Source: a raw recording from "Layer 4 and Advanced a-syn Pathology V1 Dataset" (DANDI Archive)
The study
Alpha-synuclein preformed fibrils, which seed Lewy-like aggregates, were injected into mouse primary visual cortex (V1), and neuronal calcium was imaged there in vivo, in layer 4 at 3-6 months after injection and, in another mouse line, at 11-13 months.

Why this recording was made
It is one of many in the collection, not chosen for what it shows, and may be uneventful. It is a spontaneous activity run in live Scnn1a-Cre:GCaMP8s mouse 1152, 6 months after injection; the file does not say whether this mouse got fibrils or was a control. Two-photon imaging of GCaMP8s, mainly in layer 4 excitatory neurons, brighter when they fire; aggregates are not labelled. Left: fluorescence, fixed contrast. Right: same field, dF/F against each pixel's 30th percentile in this clip, 0% (black) to +77% (white); fine speckle is noise, embossed edges are tissue motion. The clip is an excerpt (raw frames 834-1433 of 3000, 10 per s), 4 averaged per frame, so 0.4 s apart, 0 to 59.6 s. Frames were rigidly aligned (largest shift 2 px), shrunk and smoothed. Spatial scale is not recorded; the picture may be rotated or mirrored.

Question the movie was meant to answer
What spontaneous activity do the labelled V1 neurons show at this stage, and how is it distributed over cells and time?

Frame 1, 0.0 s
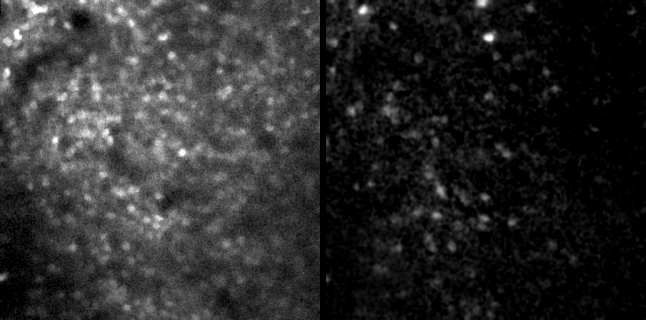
These are layer 4 excitatory neurons of mouse primary visual cortex: small, densely packed cells that, in healthy cortex, receive thalamic input, excite one another and pass the signal on to layer 2/3, while local inhibition keeps firing sparse. When one spikes, calcium enters through voltage-gated channels and GCaMP8s brightens within tens of milliseconds, fading more slowly, so each 0.4 s frame sums recent spiking rather than resolving single spikes. The labelled somata crowd the field over a diffuse haze, probably neuropil and out-of-focus cells, and the dark gaps and curved band are probably blood vessels blocking light. Resting brightness differs between cells through expression and depth as well as activity.

With no stimulus reported, the run asks how recurrent and ongoing inputs drive these cells six months after injection. Seeded alpha-synuclein could disturb synapses and excitability, but this animal's treatment is unknown and aggregates are unlabelled, so activity alone cannot reveal pathology.

At this moment the network is in a sparse, low-activity state: a few separated cells show strong dF/F, a few dozen others are weakly raised, and most sit near baseline. The brightest resting cells are not all the most active. Some weak neighbours lie in small groups, which may reflect shared input or blurred neuropil.

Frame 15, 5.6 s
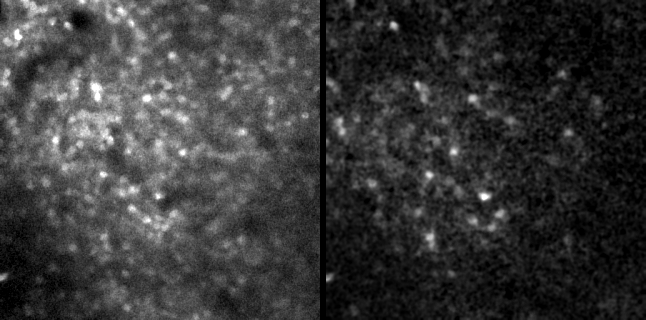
The network stays sparse, but the set of active neurons turns over within seconds, with no wave crossing the field. Most cells raised at the start fade, and by 0.8 s almost the whole population is quiet. The strongest of them, in the upper middle of the field, is the exception: it only halves, holds through 2.4 s and fades by about 4 s, so it probably kept spiking. A central neuron fires by 2.0 s, dims, and brightens again at 3.6 s, when a second neuron beside a dark, probably vascular, gap joins it. That second cell stays bright through 5.6 s. Because GCaMP8s signals usually fall within about a second, its persistence probably means repeated spiking rather than one slow decay; a close pair of somata is also active from 2.8 s onward.

The haze rises around 1.2-3.2 s and again by 5.6 s, the second time with more scattered cells, most clearly in the densely labelled half. This could be a modest shared rise in synaptic drive, recruiting neuropil and some somata, perhaps with arousal, though a change in focus or brightness could add to the haze. The single-cell events are too local for either to explain.

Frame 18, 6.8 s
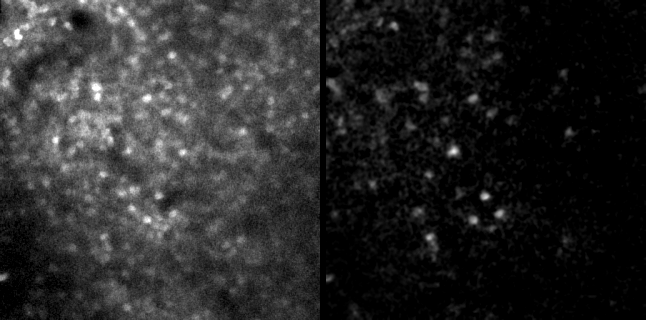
The shared rise breaks off while a small set of neurons keeps firing. Haze and weakly raised somata drop by 6.0 s, partly return at 6.4 s and are nearly gone at 6.8 s. A brief common drive to neuropil could end this way, but the background also darkens where few cells are active and it reverses within 0.4 s, so a focus or field-wide brightness change could contribute.

Individual cells follow their own courses. A neuron near the middle of the field, which had already jumped by 5.6 s, strengthens slightly to 6.4 s and stays high as the background collapses, so it is probably still firing. The cell beside the dark gap, near the top of the dF/F scale at 5.6-6.0 s, dims gradually but is still active, while two close neighbours hold, and another cell nearer the middle fades.

Because these somata outlast the haze, blurred neuropil cannot account for them. Their sustained signals probably reflect continued spiking from recurrent or thalamic input, although overlapping activity alone does not show that they are connected.

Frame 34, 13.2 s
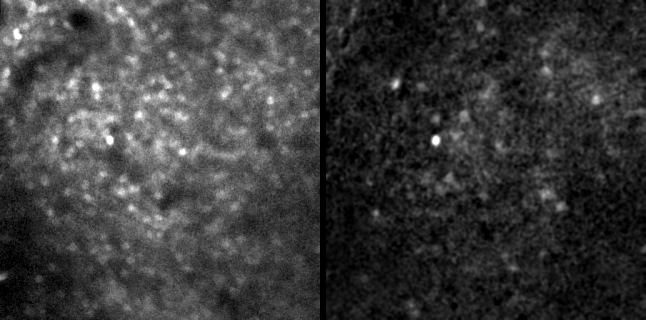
Activity passes from one small set of neurons to another, and then the whole field brightens. The neuron near the middle that was active at 6.8 s first strengthens to about 7.6 s, when a cell beside the vessel also peaks and several weaker cells in the dense half are raised although the haze is low; this brief overlap therefore does not come from the background. The middle neuron then fades, as does the close pair. The cell beside the dark gap lasts longer, weakening by 11.2 s and no longer standing out at 13.2 s. Meanwhile a different neuron switches on by 8.8 s and is still near or above the top of the dF/F scale at 13.2 s. More than 4 s of signal far outlasts one GCaMP8s decay, so this cell is probably firing repeatedly. A close neighbour joins it by 10.0 s but fades sooner, which suggests partly shared local drive with each cell's spiking set by its own inputs.

The haze is lowest around 9.2-11.2 s, then rises at 12.0 s, dips, and is high again at 13.2 s, with new weak somata. A shared synaptic drive could do this, but embossed edges near the vessel at 13.2 s indicate tissue motion, so a focus shift may contribute to the haze and to the apparent change in weaker cells.

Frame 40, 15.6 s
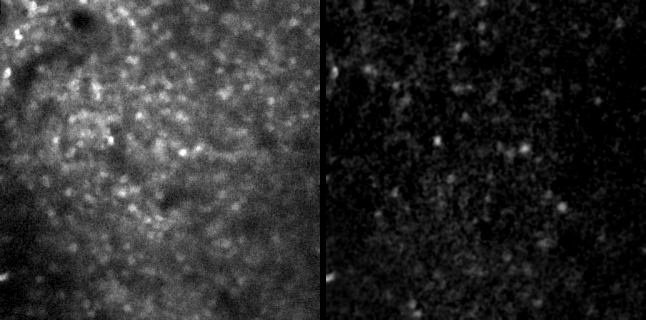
The active set turns over again, partly one by one and partly in a small cluster of onsets around 14.0-14.4 s. The long-firing cell, strongest at 13.2 s, declines gradually and is still above baseline at 15.6 s. A nearby neuron jumps up at 13.6 s, holds through 14.4 s, then fades. At 14.0-14.4 s two cells in the denser half and a third, farther across the field, switch on nearly together. The first two fade from 14.8 s, while the far cell stays high to 15.2 s and is dimming by 15.6 s. Weak signals beside it, which began earlier, could be neighbouring somata or processes with partly shared input. Of another close pair, one member brightens around 14.8 s as the other weakens, so proximity does not impose a common firing pattern.

The haze falls sharply by 13.6 s, returns fully at 14.4 s and is low again by 15.6 s. Its return coincides with the cluster, so brief shared input is possible, but these cells rise well beyond the haze, and the far cell outlasts it. The swings are as fast and broad as focus or brightness changes would be.

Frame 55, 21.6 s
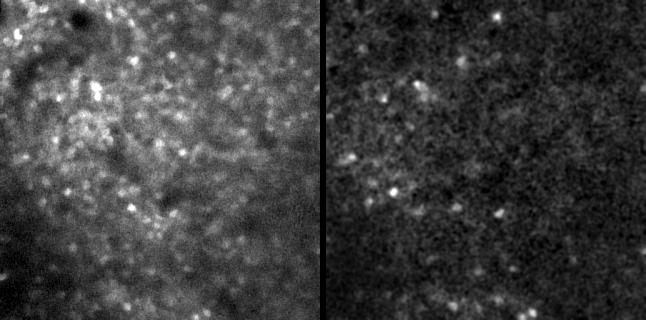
The network passes through a lull and then recruits a new, widely scattered set of neurons, several of them active together rather than one after another. The cells firing at 15.6 s fade, and by 17.6 s almost no soma stands out. By 18.4 s new cells rise, including a close cluster in the densely labelled area, one far from it, and two below the middle of the field. A cell that was only weakly raised during the lull becomes the strongest by 19.6 s and stays bright to 21.6 s, so it probably went from few spikes to repeated firing. More cells join by 21.6 s, among them a close pair at the field's edge.

The haze rises to 19.6 s, collapses by 20.4 s and returns by 21.6 s, yet most of the same neurons remain visible throughout. Their overlap therefore is not just the background; it may reflect shared recurrent or thalamic drive. Such fast, field-wide swings weaken the neuropil explanation and favour focus or brightness changes, which also exaggerate the lull and the late recruitment.

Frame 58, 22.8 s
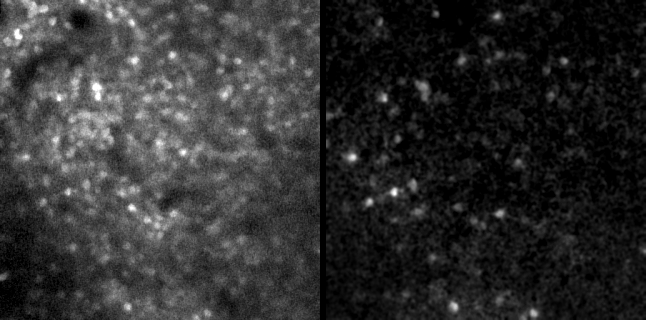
The network holds its scattered co-active state instead of turning over, and a few more neurons join while others drop out. The strongest cell is still high at 22.8 s, over 3 s after it became the most active, so it has probably kept firing. Its close neighbour rises by 22.0 s and stays up, and a cell nearer the edge of the field is brighter at 22.8 s even as the haze falls sharply, which points to new spiking in that cell.

Other responses are shorter. A neuron in the sparser half switches on at 22.4 s and is already dimming 0.4 s later, consistent with a brief burst, with weaker cells appearing near it. In the tight cluster of the dense area, one member is strongest until 22.4 s, then drops to the level of its neighbours.

Shared drive may be keeping many cells excitable, with local inputs and inhibition setting how long each fires. The drop in haze at 22.8 s is again field-wide, so the general dimming cannot be read as the episode ending.

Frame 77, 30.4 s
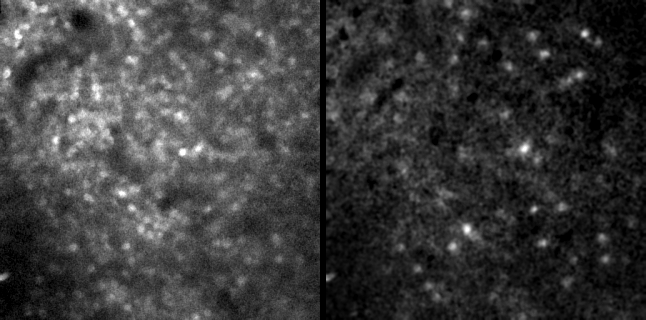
The network appears to run down into a lull and then recruits a different set of neurons, mostly in the sparser half. The cells strongest at 22.8 s dim, while a close neighbour in the dense area, only weakly raised before, peaks around 24.0-24.8 s and then fades, still faintly raised at 28.0 s. Another neuron near the vessel fires at 24.0-25.2 s, and a third in the dense area joins by 25.2 s. By 26.4 s few somata stand out, but the whole field is then at its darkest, about a tenth below baseline. Compared with their own surroundings, nearly as many cells remain active as usual, so the quiet is partly a brightness effect.

From 28.0 s a neuron near the middle of the field builds up, becoming strong by 30.4 s. That gradual rise probably reflects repeated firing. One below it also strengthens after 29.2 s, as scattered cells appear across the sparser half.

The haze rises at 29.2-30.4 s, as shared input to neuropil could make it, but cell-sized dark spots and paired dark streaks near the vessel suggest tissue or focus shift. Some cells may therefore have moved into view, so the strong, gradually building responses are the safer evidence of spiking.

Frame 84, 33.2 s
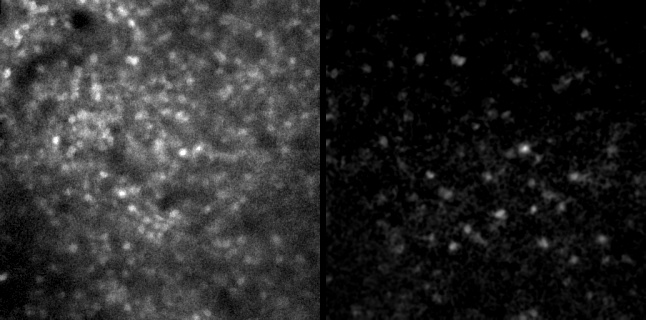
The network keeps handing activity between small sets of neurons, while one cell near the middle of the field persists throughout. That cell is still the strongest at 33.2 s, although dimmer than at 30.4 s, so it has probably kept spiking. Below it, the neuron that was strong until 30.8 s drops sharply by 31.2 s as its close neighbour overtakes it; that neighbour climbs further to a peak at 32.0 s, then weakens too. The sequence could reflect staggered responses to partly shared input, but does not show one driving the other.

In the denser half, a neuron near the vessel is prominent only around 31.2 s, consistent with a short burst. Another builds from 32.0 s and stays up to 33.2 s, when a cell below the middle also brightens.

The haze collapses from 32.4 s to 33.2 s, first mainly in the dense half. Reduced neuropil input could contribute, but uneven focus or brightness change remains likely. The somatic signals that hold or rise against this fall are better explained by local spiking.

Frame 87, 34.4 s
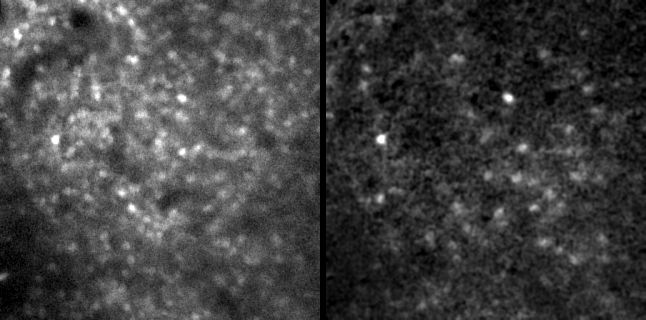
Two widely separated neurons switch on almost together while the previously dominant cell winds down. Both jump between 33.6 and 34.0 s: one in the upper middle of the field, which barely stood out before, and one at the edge of the dense cluster, only faintly raised until then. They stay very strong at 34.4 s, the first brightening further, so each probably fired a burst or kept spiking. Shared input could have triggered both, but one coincidence at this time resolution may be chance.

The long-active middle cell keeps dimming, consistent with declining spiking, and two cells below it also fade. A moderate signal appears below the middle cell by 34.0 s and persists.

The haze bottoms out at 33.6 s, then rebounds everywhere. Cell-sized dark spots near the upper neuron suggest another focus shift, so the weak late signals are uncertain; the two large responses are too local and strong to come from haze, though focus may have helped reveal the upper cell.

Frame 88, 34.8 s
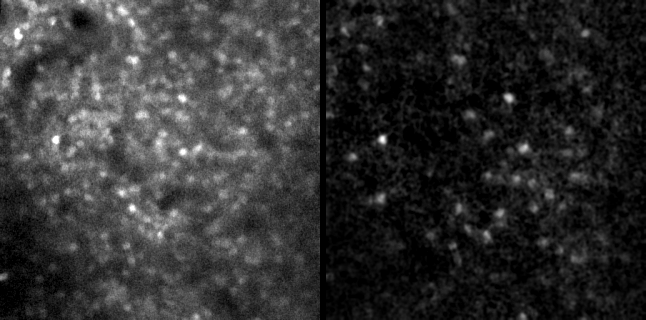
The two neurons that had just switched on are past their peak but still the strongest in the field. The upper one dims more, while the one at the edge of the dense cluster stays very high. Slow GCaMP8s decay or a few further spikes would both fit over 0.4 s.

A new neuron joins them just below the dark, probably vascular, gap beneath the middle of the field. It was barely above background at 34.4 s and is now clearly raised in raw fluorescence too, so it probably fired. A moderately active cell near the middle also brightens, while several somata around the gap hold their level or stand out more clearly. Their overlap could reflect shared local input, but does not show that they excite one another.

The haze collapses across the field again, within one frame. The new and strengthening somata rise against that fall, which favours spiking, although a focus shift could sharpen some of the weaker ones.

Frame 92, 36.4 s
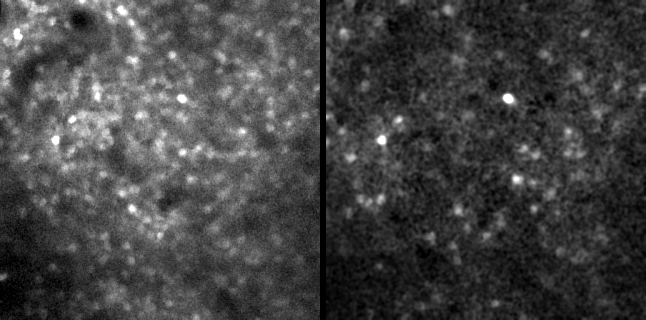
The two neurons that dominated at 34.8 s stay active rather than decay away, but not in the same way. Both stand out even when the haze nearly vanishes at 35.2 s. The one at the edge of the dense cluster hardly pauses: its small dip at 35.2 s only follows the darkening of its surroundings, and by 35.6 s it is back at the top of the dF/F scale, so it has probably kept spiking. The upper neuron does weaken, reaching its low point around 35.6 s against its surroundings, then jumps at 36.0 s and strengthens further by 36.4 s, which favours renewed spiking over slow GCaMP8s decay. The different courses suggest separate drive rather than a shared trigger.

A close neighbour of the cluster-edge cell switches on at 36.0 s and persists, with a faint thread between them that could be a dendrite but does not show a synapse. Below the middle, another neuron builds from 35.6 s and becomes strong at 36.4 s, while the cells around the vascular gap fade and the middle cell weakens relative to its surroundings.

The haze recovers field-wide by 36.4 s, last in the lower part, and dark spots flank the upper neuron, so focus may inflate its rise and the weakest new signals.

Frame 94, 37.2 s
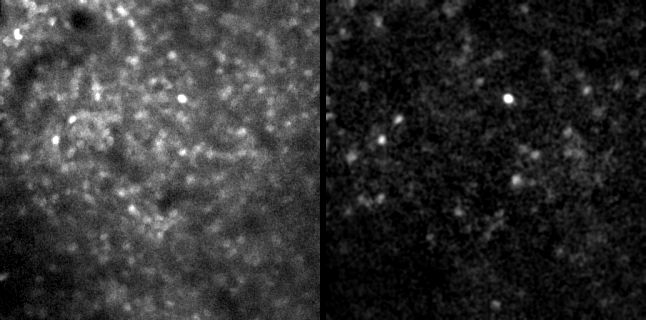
The co-active set holds together but begins to diverge, with one neuron sustaining its output while its partners wind down. The upper neuron stays at or above the top of the dF/F scale through 37.2 s even as the haze falls in two steps. Its signal therefore does not depend on the background rise at 36.4 s, and it has probably kept spiking, although clipping hides any small decline.

The cell at the edge of the dense cluster starts to dim but remains the brighter of its pair. Its close neighbour slips only slightly and holds or gains against the falling haze, so the gap between them narrows without closing: partly shared drive could have recruited both, but each keeps its own time course. The neuron below the middle also fades, and a small trio in the dense half weakens.

A cell near the vessel and one in the sparser half stand out by 37.2 s against the falling haze, probably from new spiking, though these weak signals could still reflect focus.

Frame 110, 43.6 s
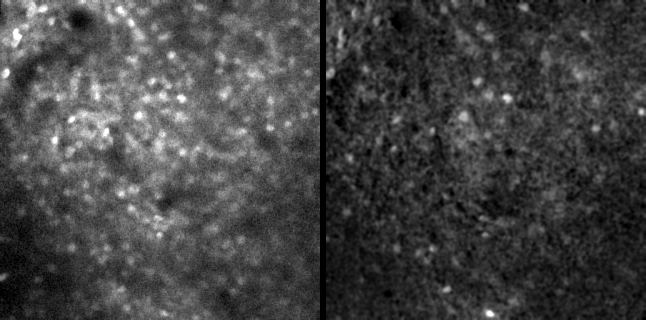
The network hands activity on again, but one neuron carries through most of the interval. The upper neuron stays near the top of the scale until 42.4 s, even when the haze almost vanishes at 41.6 s, and has clearly dimmed by 43.6 s. Allowing for the brief dip around 35 s, it was active for about 9 s, so it probably kept spiking until its drive waned or inhibition grew.

Other cells have shorter bouts. By 38.4 s a neuron near the vessel and one below the vascular gap are strongly active. The one near the vessel stays very high to about 41.2 s and is still raised near 42.8 s. The one below the gap falls to about half its peak by 40.0 s, brightens again at 40.4-40.8 s and then fades, which suggests two bouts. A neuron in the sparser half peaks near 39.2 s and declines sooner, while a close neighbour of the upper neuron stands out from 40.4 s. Such different durations suggest that each cell's own inputs set its bout.

At 43.6 s the haze returns with embossed edges near the vessel, so tissue motion may explain many weak signals. A cell at the field's edge, building since 41.6 s, is more likely to be truly firing.

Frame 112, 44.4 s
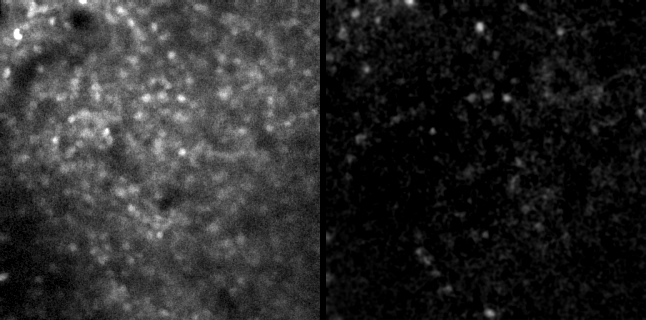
The active set turns over again: most of the cells raised at 43.6 s fall back while one new neuron fires. That neuron, well above the middle of the field, barely stood out before, rises clearly at 44.0 s and is among the strongest at 44.4 s. Its rise runs against a steep fall in the haze and also shows in raw fluorescence, so it probably spiked.

The bright cell in the upper middle keeps fading step by step, while the one at the field's edge is still strong at 44.0 s and drops more sharply by 44.4 s; both fit falling spike rates and GCaMP8s decay, on separate schedules. A neuron below the upper-middle group is nearly lost by 44.4 s, while a small cell beside that group becomes visible, possibly taking part in a brief local bout.

The haze collapses in two steps, and several resting cells change brightness at once, including some near the vessel. A focus or brightness change may therefore deepen the dimming and explain a new bright spot at the field's margin there.

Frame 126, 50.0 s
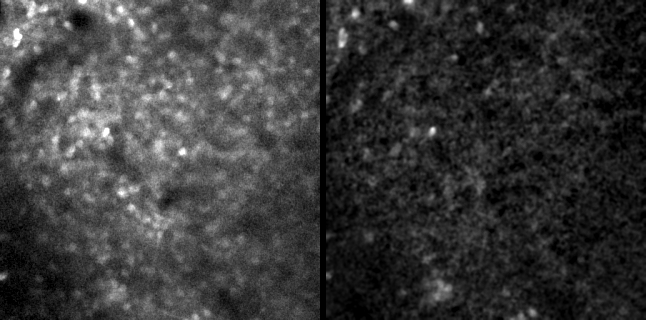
The network gathers into a stronger, partly clustered bout, then quietens. At 45.2 s only scattered cells are raised. By 46.4 s a group at the lower margin is active together with two neurons beside the vascular gap, and at 47.2 s a dense-area neuron and one nearer the middle become strong as the haze falls. Both also brighten in raw fluorescence, so they probably spiked. The marginal group may share local input.

Most of these cells dim through 48.0-49.2 s, consistent with falling spiking and GCaMP8s decay, but the whole field darkens at the same time and is about 13% below baseline at 48.8 s. The near silence then is partly this loss of brightness; the marginal group and a few others stay raised against their surroundings. The neuron well above the middle, reduced at 45.2 s, is active again from 46.4 s and outlasts most others, suggesting renewed firing.

From 49.6 s a close neighbour of the dense-area neuron rises, and at 50.0 s it stands out. It was bright at 45.2 s and nearly lost in between, so it has probably fired again, although streaks near the vessel accompany its return and a slight focus shift may add to it.

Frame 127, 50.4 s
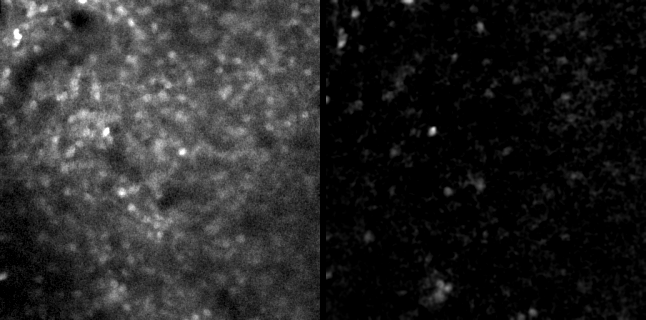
The network stays in its lull, with a few neurons active independently of the falling background. The dense-area neuron that stood out at 50.0 s is still the strongest, barely dimmer although the haze has nearly vanished around it. Its persistence favours true spiking, although 0.4 s cannot rule out a lasting refocus. A weaker neighbour beside it fades almost to baseline, so the two do not share the same course.

Beside the vascular gap, a small soma that barely showed before is now distinct, probably from a few spikes, while the patch next to it and the group at the lower margin keep their weak signals. Residual GCaMP8s calcium or low-rate firing would fit these.

The haze falls more in the dense and lower parts than in the far sparse half. This unevenness suits a tilt or focus change, though reduced local neuropil input could contribute.

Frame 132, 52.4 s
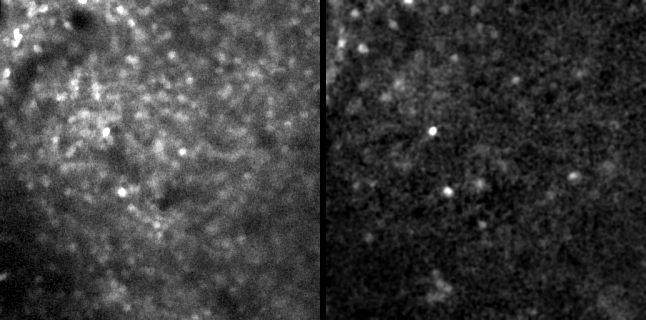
The network leaves its lull through a few neurons that build up at different times, not through a burst shared by all. The dense-area neuron never falls back: it brightens by 51.2 s, while the haze is still low, and stays near the top of the dF/F scale to 52.4 s. More than 2 s of strengthening signal favours repeated spiking over a passing focus shift.

The small soma beside the vascular gap grows from faint to strong, with its clearest step at 51.6-52.0 s and a matching rise in raw fluorescence. A cell in the sparser half appears by 50.8 s and is stronger by 52.0 s, and one near the vessel rises from 51.6 s. Their staggered gains suggest separate inputs, while the lower-margin group weakens slightly.

The haze returns gradually over about 1.5 s, which could reflect growing neuropil drive, but a raised strip at the field's edge near the vessel keeps tissue shift possible.

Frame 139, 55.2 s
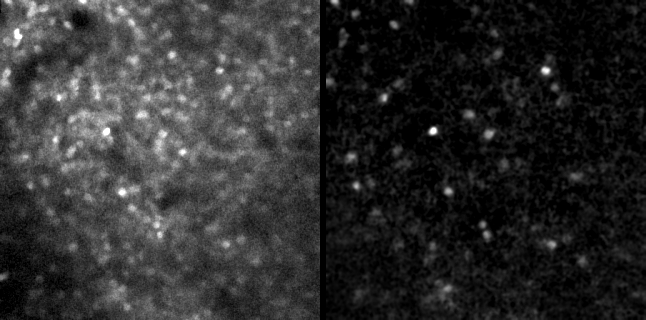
The network now has many scattered neurons active together, in contrast to its staggered start. A cell beside the vessel is strong by 53.2 s. Between 53.6 and 54.4 s, a strong cell in the upper sparser half, two nearer the middle, several in the dense half and one toward the lower margin all rise. The haze is brightest at 54.0 s, about 18% above baseline, which enlarges every signal then. Most cells remain distinct at 55.2 s although the haze has fallen steeply, so they probably spiked. Brief shared recurrent or thalamic drive could have recruited them, but separately driven bouts that happen to overlap, boosted by the brightness, would look much the same.

The dense-area neuron stays at or near the top of the scale throughout, now over 5 s after it first stood out, which favours continued firing, although clipping hides changes in rate. The soma beside the vascular gap also holds, through 54.4 s, and then falls largely with its surroundings, so it gives no clear sign of slowing.

Below the gap, one neuron builds to a peak around 53.6-54.0 s. A close neighbour is clearly raised by 54.4 s and slightly outlasts it, consistent with partly shared input but separate firing, not proof of one driving the other.

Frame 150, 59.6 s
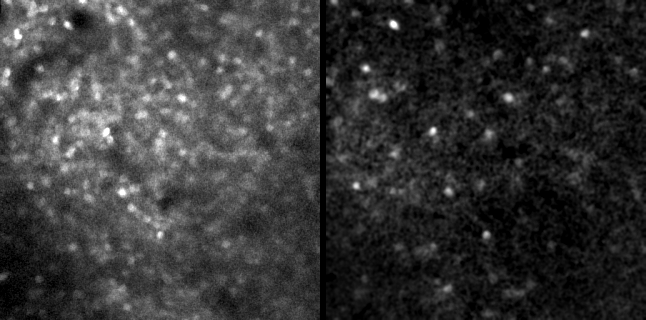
The network ends the clip by dissolving its shared bout and handing activity to new neurons one by one. Most cells recruited around 54 s fade by 56.8 s, and the upper sparse-half neuron declines more slowly, as falling spike rates would produce. The dense-area neuron stays near the top of the scale until about 58.8 s and is only slightly dimmer at the end, after some 10 s of probable sustained firing.

The neuron beside the vessel that was strong around 54 s fires again, strong by 57.6 s and holding to the end. Others switch on by 58.8 and 59.6 s, including one in the upper middle. In the dense half, a neighbour joins an already active cell and outshines it. Of the pair below the vascular gap, only one refires clearly, near 58.8 s, so close cells again share drive incompletely.

The haze vanishes at 56.0 s and then returns, possibly from focus or brightness changes, but these strong local responses differ in timing. Across the minute, activity remains sparse and scattered, with a few long bouts and loose overlaps that need not be coordinated; without treatment identity, none of it can be assigned to pathology.

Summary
Layer 4 excitatory neurons receive thalamic input and excite one another, while inhibition normally keeps their firing sparse; GCaMP8s reports spiking through the calcium that enters each cell. Throughout this minute only a small, scattered fraction of labelled neurons was active: on average about 10 of some 200 responsive spots, roughly 5%. Membership changed within seconds, with no wave crossing the field. Activity often passed between cells one by one or in small groups, with real lulls near 17-18 and 50 s. The apparent silences at 26-28 and 48-49 s were partly a darkening of the whole field. More cells were active together around 22, 31, 46-47 and 54 s, but once each cell is compared with its own surroundings this overlap is about what independent bouts would give, so shared drive is possible, not shown. Most responses were short, but an upper-middle neuron was active from 34 to about 43 s with a brief dip, a dense-area neuron from 49.6 s to the end, and a cell beside the vascular gap from about 3 to 11 s, probably by repeated spiking. The haze swung by about 13-18% around baseline, often within 0.4 s and by similar proportions in dense, sparse and dim areas. These swings did not track sideways tissue shift, so a brightness change or diffuse neuropil signal explains them at least as well as focus, whereas the strong single-cell signals kept their own time courses.

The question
The movie answers the question partly. Spontaneous activity is sparse and spread across the dense and sparser halves, with staggered single-cell bouts that sometimes overlap. The frames at 21.6, 34.8 and 59.6 s show scattered sets with differing membership; 44.4 s shows few active cells as the haze collapses. The intervals 34-43 s and 50-59.6 s show long bouts. Frames 0.4 s apart cannot give spike rates or firing order, clipping hides the strongest changes, and brightness swings and tissue shifts make weak signals and synchrony uncertain. In another fibril model, layer 2/3 neurons of somatosensory cortex showed raised spontaneous activity and synchrony nine months after injection (PMC8643497). With treatment unknown, aggregates unlabelled and no comparison animal, nothing here can be called abnormal or assigned to alpha-synuclein.

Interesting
1. Several neurons sustained activity for about 7-10 s while their neighbours changed. They could receive persistent drive, be unusually excitable or clear calcium slowly. I am fairly sure of the long signals, unsure of the cause. Targeted patch recording during imaging, compared between fibril and control mice, would test this.

2. Some neurons return after quiet gaps: one below the vascular gap is active near 24-25, 38-41, 47, 54 and 59 s, one near the vessel at 24-26 and 38-43 s, and one near the middle at 14-16 and 29-35 s. A subset may be recruited preferentially. I am moderately sure; one minute is short. Counting each cell's events over the full run and repeat sessions, against shuffled data, would test it.

3. Close neighbours often joined the same episode but peaked or ended separately (around 31 and 54 s), suggesting partly shared input. I am only moderately sure, because neuropil and field-wide brightness contaminate neighbours. Faster, motion-corrected imaging with neuropil subtraction, then single-cell optogenetic stimulation, could separate shared drive from direct coupling.

